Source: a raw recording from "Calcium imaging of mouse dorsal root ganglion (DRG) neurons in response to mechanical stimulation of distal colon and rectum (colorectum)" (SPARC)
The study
The authors image whole DRGs ex vivo, still connected to the colorectum, while applying mechanical stimuli (distension, mucosal shear) and then chemicals to the gut, to characterise colorectal sensory neurons and map which ganglia hold them.

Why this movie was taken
It is one of many routine recordings, not chosen for what it shows, and may be uneventful. T13 ganglion, female mouse, 18.2 weeks, saline group. VGLUT2 sensory neurons express GCaMP6f (brighter when calcium rises); widefield. The stimulus, read from the file name, is fluid flow along the colorectal lining (20-30 ml/min in the record); onset times are not recorded. Only a small share of the neurons serve the colon. 'Lyr2' probably means a focal layer (unsure). Top: fluorescence as deposited, reduced in size. Bottom: same field, aligned, each spot's rise over its baseline relative to its surroundings (black none, white 4%), lightly smoothed; it hides field-wide changes, and focus shifts, movement or debris can light it up; rings or crescents are probably dust. 175 frames, one in 12 kept, over about 35 s (timed from this mouse's other recordings), so brief events can be missed. Scale not recorded.

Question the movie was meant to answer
Do any neurons in this ganglion change calcium during mucosal shear, and if so, which, when and for how long?

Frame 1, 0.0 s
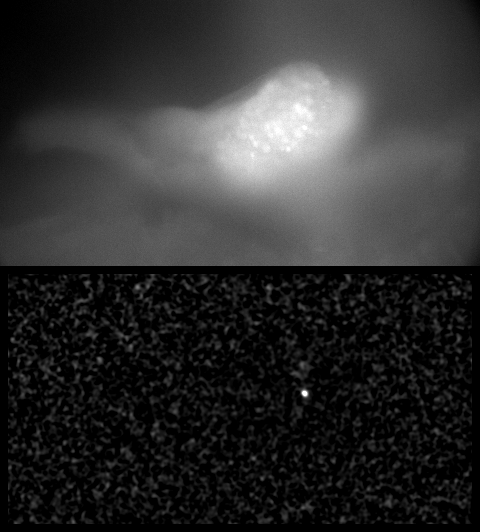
The T13 ganglion is a packed cluster of sensory cell bodies on a spinal nerve. Each neuron sends one branch of its axon to the periphery and another to the spinal cord. The few that serve the colorectum have endings in the gut wall, where fluid dragging along the mucosa may open mechanically gated channels, directly or through signals from the epithelium. If the ending fires, spikes travel up the axon and can invade the soma, opening voltage-gated calcium channels there. GCaMP6f in the VGLUT2 neurons then brightens, and fades over a second or so as calcium is pumped out, so the soma serves as a remote readout of the gut.

Many somata are visible as round bodies within the glowing ganglion, with the paler nerve leading away. Their differing resting brightness probably reflects GCaMP level and depth as much as calcium. Against its own baseline, only one compact, soma-sized spot among the brighter cells stands well above the noise, so one neuron probably already has raised calcium while its neighbours are quiet. Because the onset of flow is unknown, this could be a shear response, spontaneous firing or activity begun before recording. Its time course will help to separate these from a focus artefact.

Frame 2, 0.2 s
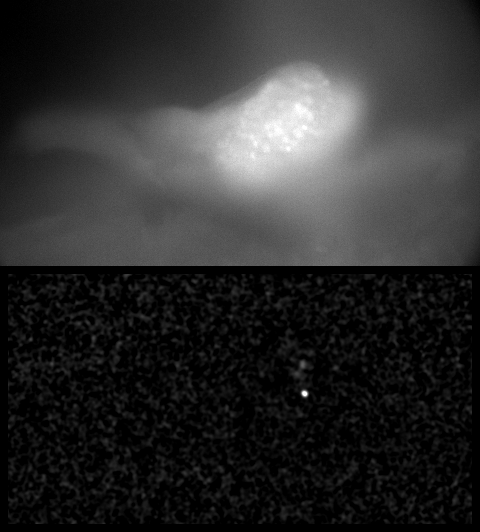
The same single neuron still holds raised calcium, while the rest of the ganglion stays at baseline. Its spot keeps its soma-like size and its place among the brighter cells, so it was not a one-frame flicker. Yet 0.2 s is short compared with the time a soma needs to clear calcium. The signal would look much the same whether spikes are still arriving from the axon or the cell is only recovering from an earlier burst. The spot is at or near the top of the 4% scale, so a small rise or fall would not show.

Just beside this neuron, a faint, diffuse patch already hinted at in the first frame is slightly clearer. It could be one or two deeper, out-of-focus neurons with a small calcium rise, or slight tissue movement, and it is too weak to count as a response yet. Nothing so far ties either signal to mucosal flow.

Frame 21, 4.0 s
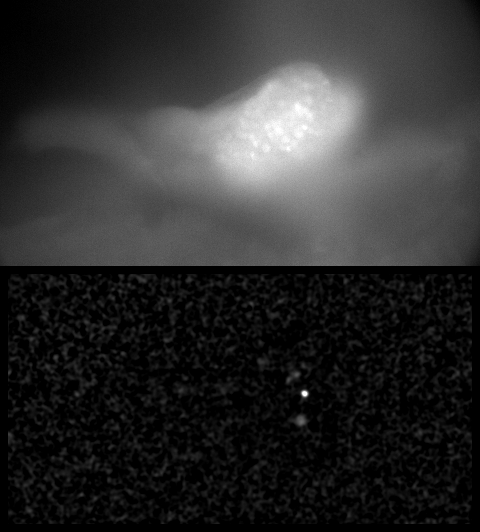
A second neuron probably begins to load calcium, while the first stays high. Toward the ganglion's lower flank, a soft, roughly soma-sized spot appears at about 0.6-0.8 s, hovers at a low level to about 3 s, then climbs to 4.0 s, though still well below the first cell. A single spike would raise GCaMP6f in a fraction of a second, so this two-stage rise suggests spikes starting at a low rate and then becoming more frequent. Its blurred edge suggests a deeper cell; sideways tissue movement is far too small to produce the rise, but a focus change could contribute.

The first neuron stays at or near the top of the scale in every sampled frame. Simple recovery from one earlier burst is now unlikely. Continued spiking or unusually slow calcium clearance would fit, but so would a fixed bright artefact, since no rise or fall has been seen.

The faint patch beside the first neuron resolves into small spots: an upper one fades after about 1.2 s as lower ones brighten by 1-2%, strongest near 2.2 s. Movement between bright somata would give only about a tenth to a quarter of this, so weak, brief calcium rises in neighbouring neurons are possible.

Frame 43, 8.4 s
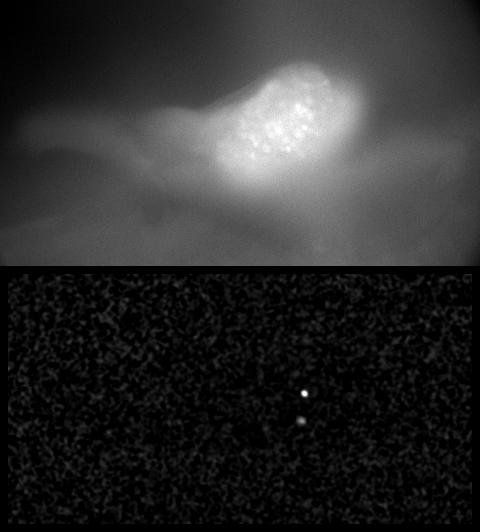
The second neuron finishes loading calcium soon after 4.0 s and then holds it. Its spot on the lower flank brightens to about 4.8 s and stays near that level to 8.4 s, with small fluctuations but no clear decay. In DRG somata, GCaMP6f usually returns to baseline within 1-2 s of a spike, and its transients begin to add up above about one spike every two seconds [PMC6513768]. A plateau of over three seconds would therefore probably need repeated spiking, with calcium entry roughly balanced by pumping. The spot has become slightly tighter, which more likely reflects a small focus or position change than calcium.

The faint spots near the first neuron fade by about 5-6 s. The tissue is drifting back by a fraction of a soma over the same seconds, but that drift is too small to account for them, so weak calcium rises ending in one or more neighbours fit better, with a focus change not excluded.

The first neuron stays near the top of the scale, so it still offers no timing. No other soma joins, and neither signal can yet be tied to mucosal flow.

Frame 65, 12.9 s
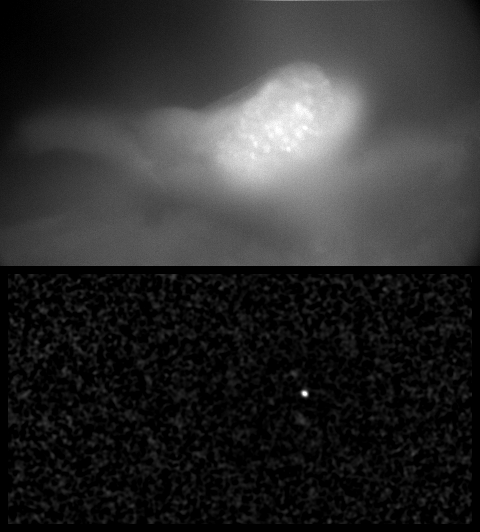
The second neuron is firing less and slowly clearing its calcium. Its spot weakens after about 8.6-9.5 s, is near half strength by 10.7 s, then lingers as a weak, smeared remnant from about 11.7 to 12.9 s. With its early rise, this makes a single episode of at least 12 s. A soma whose spikes stopped abruptly would usually recover within 1-2 s, so a fall spread over more than four seconds suggests firing that tapers, with the lingering remnant perhaps fed by occasional spikes. Slow clearance by pumps and mitochondria, or slow focus drift, could also smooth the decline.

The first neuron stays near the top of the scale throughout, so the decline is not shared across the ganglion. A weak patch near it flickers from about 9.9 s. A broad, faint patch also appears on the lower flank from about 9.3 s and is clearest at 11.5 s, well apart from the second neuron and about three times as wide as the first. It could be deep, out-of-focus tissue or a deep soma, and is too faint to count as a response. Without the flow times, the second neuron's episode could be an adapting shear response or a spontaneous bout.

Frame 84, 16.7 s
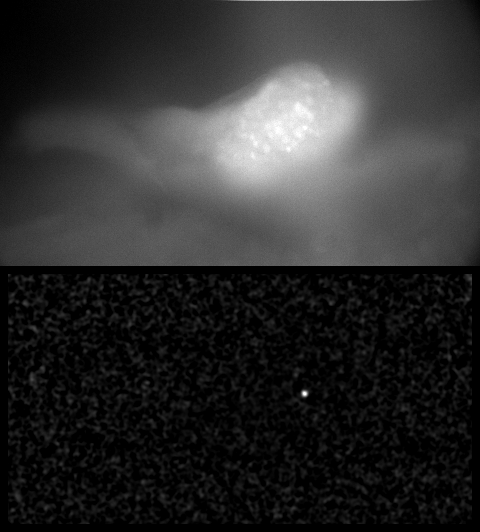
The second neuron has now probably returned to its resting calcium. At most a trace remains on the lower flank at 13.5 s, and nothing stands above the noise there from 14.1 s to 16.7 s. It does not fire a detectable second bout, so if flow is still running, this cell is no longer responding strongly enough to see. Ending of the stimulus, adaptation of its gut ending, or the close of a spontaneous burst would all look like this. A slow focus excursion that has reversed also remains possible.

The first neuron still holds its high signal in every sampled frame, now for nearly 17 s. Its spot looks slightly smaller and rounder than at 12.9 s, which could be the start of a slow calcium decline or just a small shift in position or focus. A tiny speck beside it stays too weak to call a response, and no other soma joins, so most neurons show no detectable calcium change.

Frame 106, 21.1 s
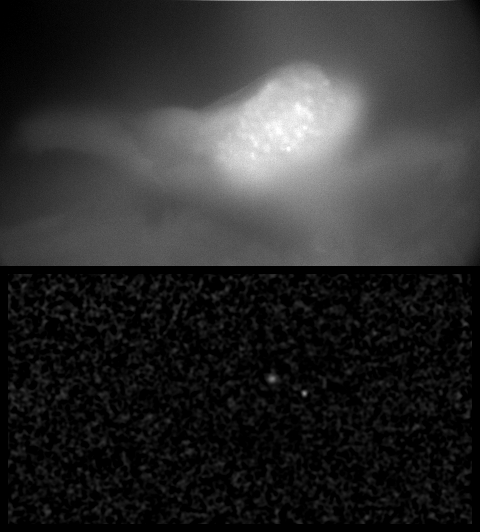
The first neuron is now losing its raised calcium, while a third neuron probably begins a response of its own. The first cell falls gradually from about 17 s, keeping roughly three quarters of its rise in fluorescence at 20.5 s. A fixed artefact is now less likely. GCaMP6f in DRG somata usually recovers within 1-2 s of a spike [PMC6513768], so firing has probably tapered, or this soma clears calcium slowly. Because its signal was at the top of the scale, a small earlier decline could have been hidden.

The third cell lies nearer the middle of the ganglion. Its soma-sized spot is faint at 19.5-19.9 s, clear by 20.3 s and still climbing at 21.1 s. A rise spread over more than a second is too slow for one spike and resembles the second neuron's climb, so calcium is probably adding up over several spikes. Its soft edge suggests a deeper soma. A focus shift could brighten one cell and dim another, but the first cell's fall starts seconds earlier and the tissue hardly moves. The staggered timing suggests individual firing rather than one shared shear onset, though differing thresholds remain possible.

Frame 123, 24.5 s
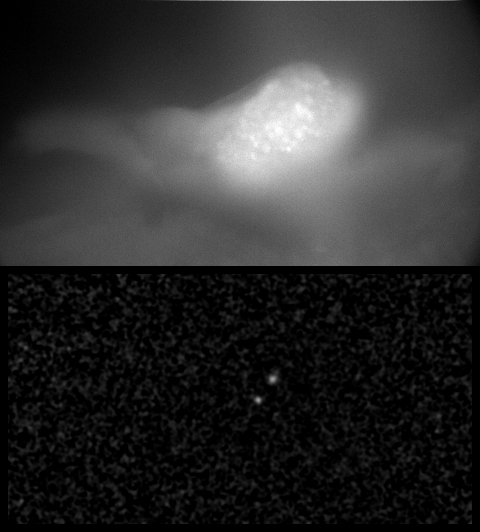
The first neuron goes on clearing calcium slowly, the third keeps its calcium raised, and a fourth probably fires a short burst. In its fluorescence against its surroundings, the first cell passes half of its rise only at about 22.9 s and has not yet reached a steady baseline at 24.5 s, although its spot has sunk into the noise of the baseline-subtracted view by about 23.5 s. A fall this gradual is several times slower than usual for GCaMP6f after spiking stops, so firing probably tapers, or this soma handles calcium slowly. A fixed artefact is now very unlikely.

The third neuron climbs to about 21.9 s and then stays bright in every sampled frame, which suggests repeated spiking.

The fourth soma, among the brighter cells near the third, is not detectable at 23.3 s, rises from 23.7 s, peaks at 24.1-24.3 s and is already falling at 24.5 s. That quick onset favours a spike burst over slow focus drift. At nearly the same time, from about 23.5 to 24.3 s, a fifth soma nearer the ganglion's edge brightens weakly, perhaps one or a few spikes. This pairing could be a shared input or chance; without flow times neither can be called a shear response.

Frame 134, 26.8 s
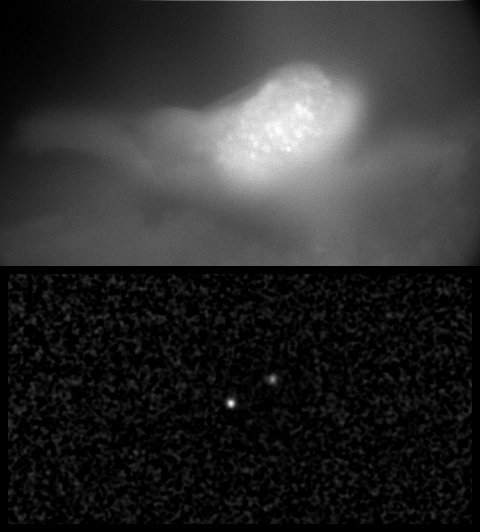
A fifth neuron probably fires a strong burst after the fourth finishes a brief one, while the third stays active. The fourth cell's spot is faint by 24.9 s and lost in the noise by 25.3 s, so its visible episode lasted only about 1.5 s. That fits a few spikes followed by ordinary GCaMP6f decay, unlike the first neuron's long signal, whose last quarter is still fading at 25.5 s.

The fifth soma, which brightened weakly at about 24 s, lies beyond the fourth, nearer the ganglion's edge. It is not detectable at 25.9 s, clear at 26.4 s and close to the top of the scale at 26.8 s. This rapid rise in a compact, soma-sized spot favours several closely spaced spikes over slow focus drift.

The third neuron holds raised calcium for about seven seconds, with small fluctuations but no clear decline, so it is probably still spiking. Such different durations suggest that the cells fire separately. A shared shear stimulus acting on endings with different thresholds and adaptation remains possible, as flow times are unknown.

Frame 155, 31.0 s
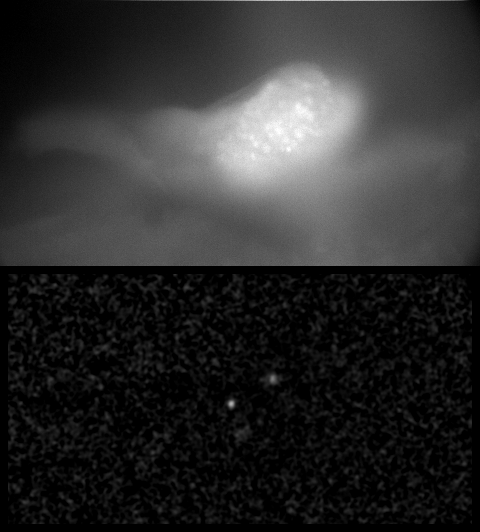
The fifth neuron probably fires in repeated bursts, its calcium rising and falling rather than clearing once. Its compact spot reaches the top of the scale at 28.0-28.2 s, falls by about half by 29.6 s, brightens again to 30.4 s and is dimmer at 31.0 s. The fall over about a second fits GCaMP6f decay as spiking pauses, and the rebound suggests a fresh volley of spikes. With one frame kept in twelve, more bursts could be hidden.

The third neuron drifts down only slightly and stays at a moderate level. It has now held raised calcium for over eleven seconds, probably through sustained low-rate firing. Because it does not follow the fifth cell's swings, shared movement or focus change explains them poorly.

A broad, faint patch appears on the lower flank at 31.0 s. It lies well away from the second neuron, at the site of the weak patch seen around 11.5 s, and the tissue shifts very slightly as it appears. It could be a deep cell or a small focus change, and is too weak to call a response. Nothing here shows whether shear drives these cells.

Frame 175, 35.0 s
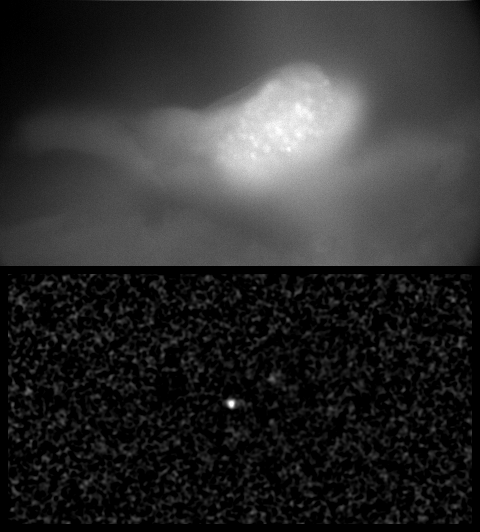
The fifth neuron stops firing long enough to clear its calcium, then probably fires a new burst, which supports the repeated-burst reading. Its spot holds to about 31.8 s, is faint by 32.4 s and is lost in the noise at 33.2-34.0 s, a decay GCaMP6f allows once spiking pauses. It reappears at 34.4 s and reaches the top of the scale at 35.0 s. Background noise is also stronger in that last frame, but the rise is already plain at 34.6 s.

The third neuron's calcium sinks to a weak remnant near 33.6 s, about 14 s after it rose, then partly recovers by 34.6 s as the fifth cell brightens again. Its firing probably slackens and picks up rather than simply ending. A slight tissue shift passes between about 31 and 33.4 s; it is too small to cause the fifth cell's loss, but a focus change with it could deepen the third cell's dip.

The broad lower-flank patch is clearest during that shift and fades by about 34 s, so it is not good evidence of a response. Overall, about five neurons probably change calcium, at different times and for about one to more than 20 s. Without flow times, shear responses cannot be separated from spontaneous firing.

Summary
Each T13 sensory neuron links a peripheral ending to the spinal cord. Spikes from the ending can invade its soma, where calcium entry brightens GCaMP6f, so the ganglion reports which neurons are firing. Most somata showed no detectable calcium change, but about five probably did, at different times. The first was already high at 0 s, stayed near the top of the scale to about 17 s, passed half of its fall at about 22.9 s and levelled out only by about 28-29 s. The second, on the lower flank, rose in two stages from about 0.7 s, held a plateau from 4.8 to about 9 s and returned to baseline by about 14-15 s. The third rose from about 19.5 s, sank to a remnant near 33.6 s and partly recovered. The fourth was active only from about 23.7 to 25.2 s. The fifth brightened weakly at about 24 s, rose strongly from 26.4 s, dipped and rebounded near 30 s, was lost in the noise at 33.2-34.0 s, and rose again by 35.0 s. Long signals probably mean sustained spiking, while dips mean pauses long enough for calcium clearance.

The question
This movie answers the question partly. Calcium very probably changes in individual neurons: the first is high at 0, 8.4 and 16.7 s but nearly gone by 26.8 s, the second is present at 8.4 s, and the third and fifth are clear at 26.8 s. Sideways tissue movement is far too small to explain these, though focus drift could shape the second and third. Their visible episodes last from about 1.5 s to over 20 s, but the first neuron's onset and the ends of the third and fifth lie outside the recording. Whether shear caused any of this is not answered, because flow times are unknown and nothing identifies these cells as colonic. Two things argue for caution. Mucosal afferents usually answer stroking with a brief burst and make up only a few per cent of mouse splanchnic colonic afferents, whose somata lie in thoracolumbar ganglia such as T13 [PMC6288476]. And the first neuron's high signal is not special to this recording (see 1).

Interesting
1. In another recording at the same focal layer, probably of distension, the soma at the first neuron's position rises in two steps, near 7-8 s and 12 s, and stays high to the end; the other four show no comparable rise. It could be a stretch-sensitive neuron whose firing or calcium outlasted distension, or a spontaneously active one. Confidence in the match is fairly high, in the cause low. Repeated distension and flow with logged times, and a long rest between, would test it.

2. Neurons differ in how long calcium stays raised, from about 1.5 s to over 20 s, and the first declines over about 10 s, when GCaMP6f in DRG somata usually recovers in 1-2 s [PMC6513768]. This could reflect slowly and rapidly adapting endings, tapering firing or different calcium clearance. Confidence in the difference is fairly high, in its cause low. Timed flow steps with axonal spike recording would test it.

3. The fifth neuron rises at about 23.5 (weakly), 26.1, 29.8 and 34.2 s, at unequal intervals of about 2.6, 3.7 and 4.4 s. Its weak rise coincides with the fourth neuron's burst, and its last with the third's recovery. Irregular bursting with chance overlaps, or partly shared input such as gut contraction or pump pulsation, would fit. Confidence in repeated rises is moderate to high, in any link low. Longer recordings with gut pressure logged, then with contractions blocked or the nerve cut, would separate these.

